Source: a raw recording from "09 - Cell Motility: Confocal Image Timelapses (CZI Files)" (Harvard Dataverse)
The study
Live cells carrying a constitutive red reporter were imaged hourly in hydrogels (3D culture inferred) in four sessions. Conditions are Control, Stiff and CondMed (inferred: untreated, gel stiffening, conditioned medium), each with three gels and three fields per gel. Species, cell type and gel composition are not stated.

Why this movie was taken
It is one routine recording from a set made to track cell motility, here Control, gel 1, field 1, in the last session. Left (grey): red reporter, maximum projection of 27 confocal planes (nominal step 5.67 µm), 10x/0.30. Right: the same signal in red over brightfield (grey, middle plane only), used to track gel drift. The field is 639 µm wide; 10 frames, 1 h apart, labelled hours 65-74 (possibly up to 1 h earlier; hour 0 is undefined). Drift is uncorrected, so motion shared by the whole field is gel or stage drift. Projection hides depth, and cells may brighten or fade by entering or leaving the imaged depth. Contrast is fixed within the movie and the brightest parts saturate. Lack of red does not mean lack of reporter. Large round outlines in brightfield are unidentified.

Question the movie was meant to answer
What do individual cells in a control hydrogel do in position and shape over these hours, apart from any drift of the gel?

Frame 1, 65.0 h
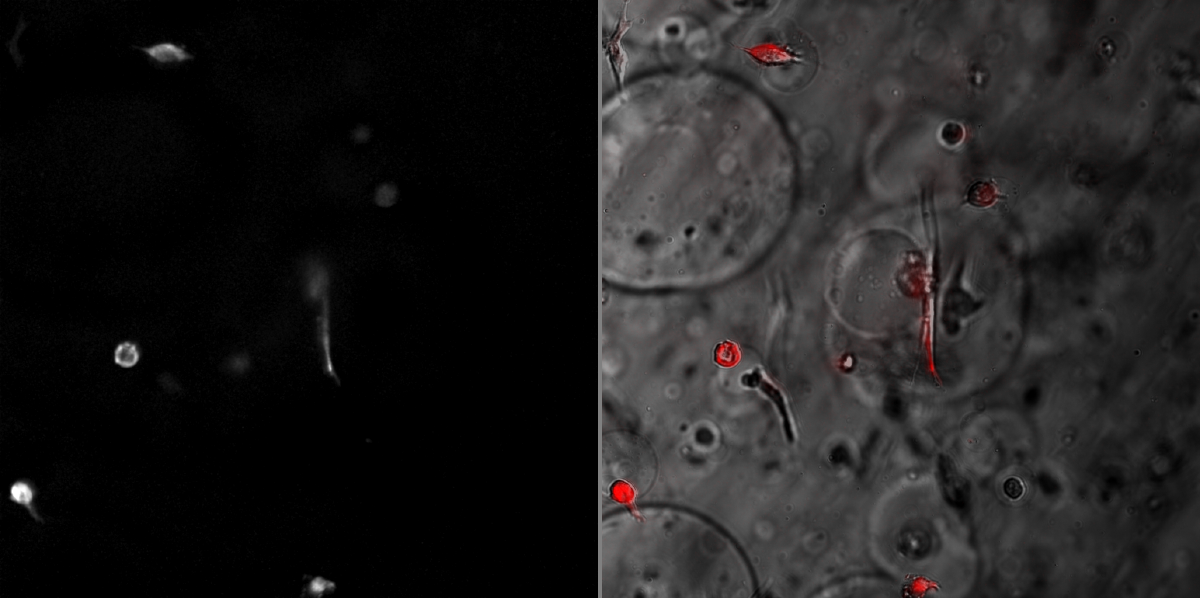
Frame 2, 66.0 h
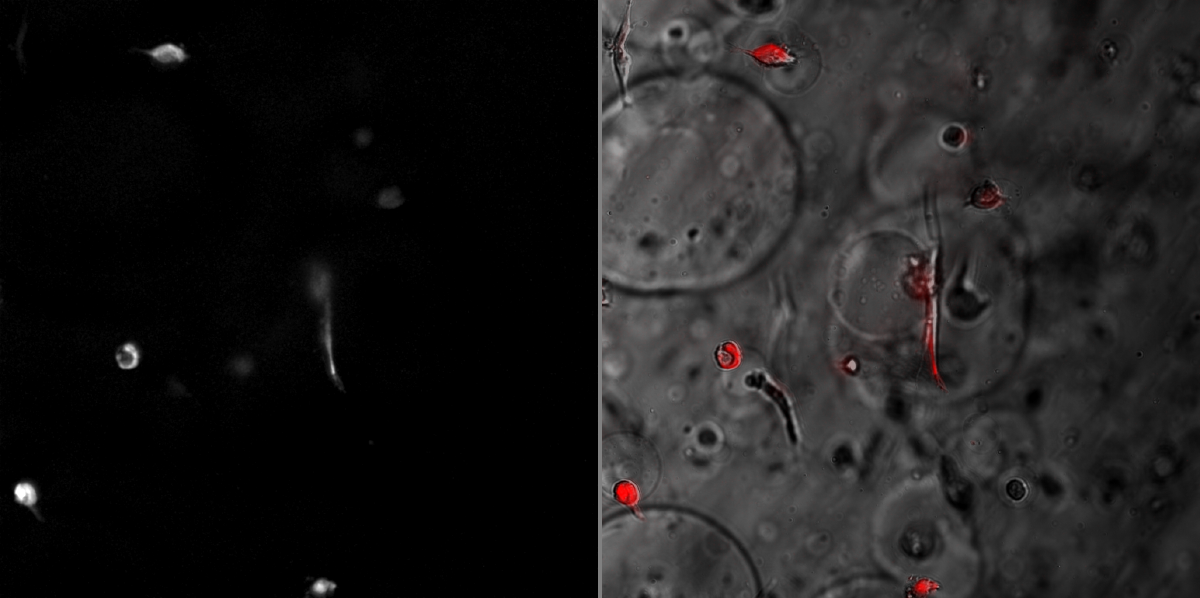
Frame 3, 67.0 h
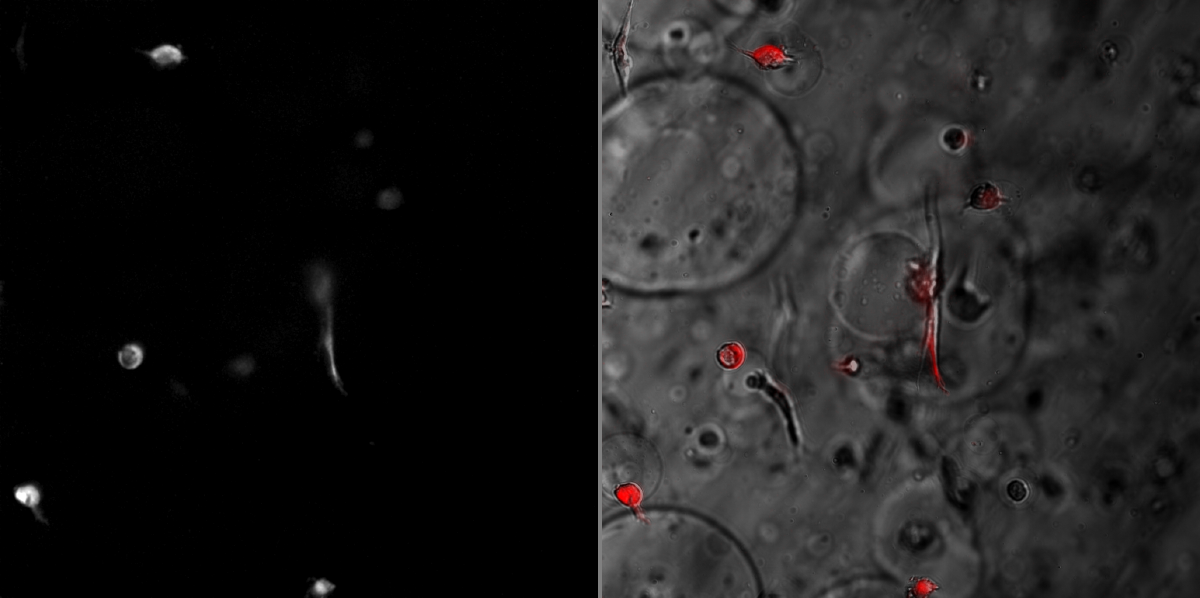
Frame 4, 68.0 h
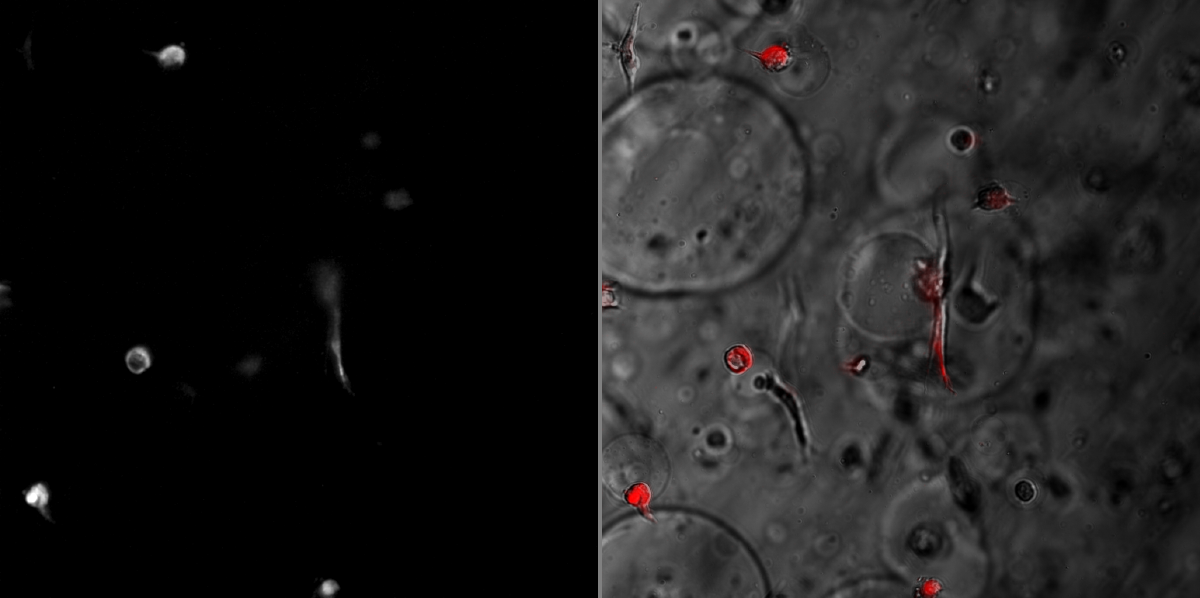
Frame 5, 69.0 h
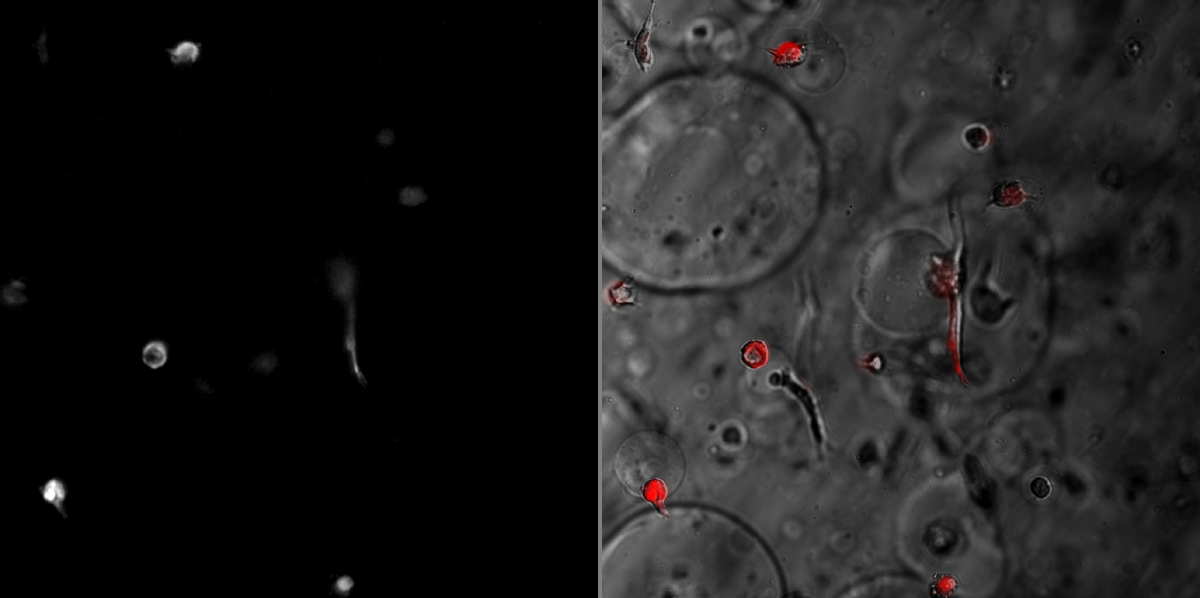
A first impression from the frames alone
A lost side branch is replaced by a thicker arm along nearly the same line. Seen: a fine, reporter-poor branch about 40 µm long persists at 65-68 h and is gone from both channels at 69 h, leaving a swelling. A stub appears there at 70 h and becomes a thick, reporter-filled arm that retraces the old course to within a few micrometres by 72 h. Reporter had begun filling the base of the old branch at 67-68 h, before its loss. Inference: the cell may reuse a channel in the gel, a residual thin strand, deposited adhesive material or an internal cortical or microtubule mark. Retracing in a gel suggests local memory, but this is one cell sampled hourly.

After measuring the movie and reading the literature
A lost cell branch regrows along its track
One cell in a gel lost a hair-thin side branch and, within one to three hours, pushed out a much thicker arm along almost the same line in the image, though what guided it was not tested.

What could not be tested comes first: the 3D paths, a random-angle null, and whether an unresolved strand bridged the gap. The event was seen in full once, in one cell, and in none of five other movies.

The cell has a long straight process. For four hours a very thin side branch leaves it and runs about 45 um through the gel. At 69 h the branch is no longer visible; at 70 h a stub appears at its base; by 72 h a thick, reporter-filled arm lies along nearly the same line.

This holds after registration on neighbouring gel features. Brightfield contrast along the old course is 8-12 grey levels at 65-68 h, 3-4 at 69-70 h, and 10-14 afterwards. Focus is slightly softer in the gap, too little to explain the loss but enough, with noise on displaced tracks, to hide a much fainter strand. The new arm lies within about 2 um of the reporter thread of 68 h, crossing it at a steeper tilt.

While the branch is invisible, a small sharp mark stays at its former tip. One of the new arm's two end twigs reaches it; the other leaves the old course. The mark could be a branch fragment, a mark in the gel, or a particle there from the start.

The other movies give mixed evidence. In a Stiff gel, a thick withdrawn arm leaves an empty tube for at least five hours, so lasting tracks occur in at least that gel; it was not re-entered. In a second control gel, a withdrawn arm regrew on its old line for roughly 10 px, then departed by 10-13 px. Of two regrowths, one kept to the old line and one left it.

The red image is a maximum projection, so two arms at different depths could appear to coincide. Brightfield is a single plane and shows both in focus, which argues for similar depth, but its depth of field at 0.30 NA is many micrometres. Clipping and rising background affect reporter levels, not the brightfield loss and return.

Guidance by something the branch left in the gel is my best explanation, at about 40%; shared geometry (25%) and a never-lost strand (20%) remain open. The cause is inferred, not shown.

The record does not mention the event and no source paper was found. The nearest paper opened, PMC6175826, already shows lasting matrix marks and channels left by protrusions and used by cells. What is left is this single sequence at the scale of one branch. Raw z-stacks at 68-72 h would be the quickest check.

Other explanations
Probabilities are exclusive and sum to 1 with the 40% above.
1. Chance or shared geometry, about 25%: a branch from the same spot on a straight shaft may fork at a similar angle. For: courses differ by 5-8 deg and cross; the other regrowth event diverged. Against: one twig ends on the old tip mark.
2. The branch was never fully lost: a strand below detection was refilled, about 20%. For: tip mark; faint reporter just before the gap; limited sensitivity in frames 5-6. Against: the new arm advances from its base with a blunt end at 70-71 h.
3. A mark inside the cell, or a pre-existing gel boundary steering both, about 10%. The swelling at the base fits the first, but would not set the course 25 um out; no continuous boundary is seen for the second.
4. Imaging artefact, about 5%: defocus, drift, clipping, or projection of structures at different depths. Both channels agree and registration is steady.

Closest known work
Nearest, opened: PMC6175826 (passages). Cancer cells in plastic hydrogels show protrusion-retraction cycles; matrix stays densified after protrusions retract; lasting channels 2-3 um wide remain, and cells migrate through channels that their protrusions opened. Same: withdrawn protrusions leave lasting marks usable by the cell. What is left as new: only the sequence of one thin branch lost and replaced by a thicker arm on nearly its projected line, once.
PMC8257581 (opened, passages): cells return to their own footprints; whole cells on 1D/2D patterns.
PMC6531543 (opened, passages): severed zebrafish axons regrow along the former path; injury, neurons, tissue cues.
PMC5893312 (opened, passages): branch counts on protrusions in 3D collagen; retracing not seen in the passages read.
PMC3857815 (opened, passages): migration in synthetic gels; no branch retracing in the passages read.
PMC6158345 (opened, passages): review of 3D protrusion; nothing relevant in the passages read.
PMC10980809 (abstract only): cells follow pre-made interfaces in gels.

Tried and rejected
Drift and defocus as sole cause of the loss were rejected. Single-frame ridge scores were set aside as the main test because displaced tracks scored as high in some frames; the straightened mean profile was used. A left-arm extent and tube-contrast test in Control_Gel2_Image2 failed (it caught a neighbour, and its control region was as contrasted), so an empty tube there is not claimed. A matched-filter, sensitivity and angle script returned no output, so the detection limit for a residual strand is an estimate. No random-angle model: one full event. No 3D comparison: no z-stacks.

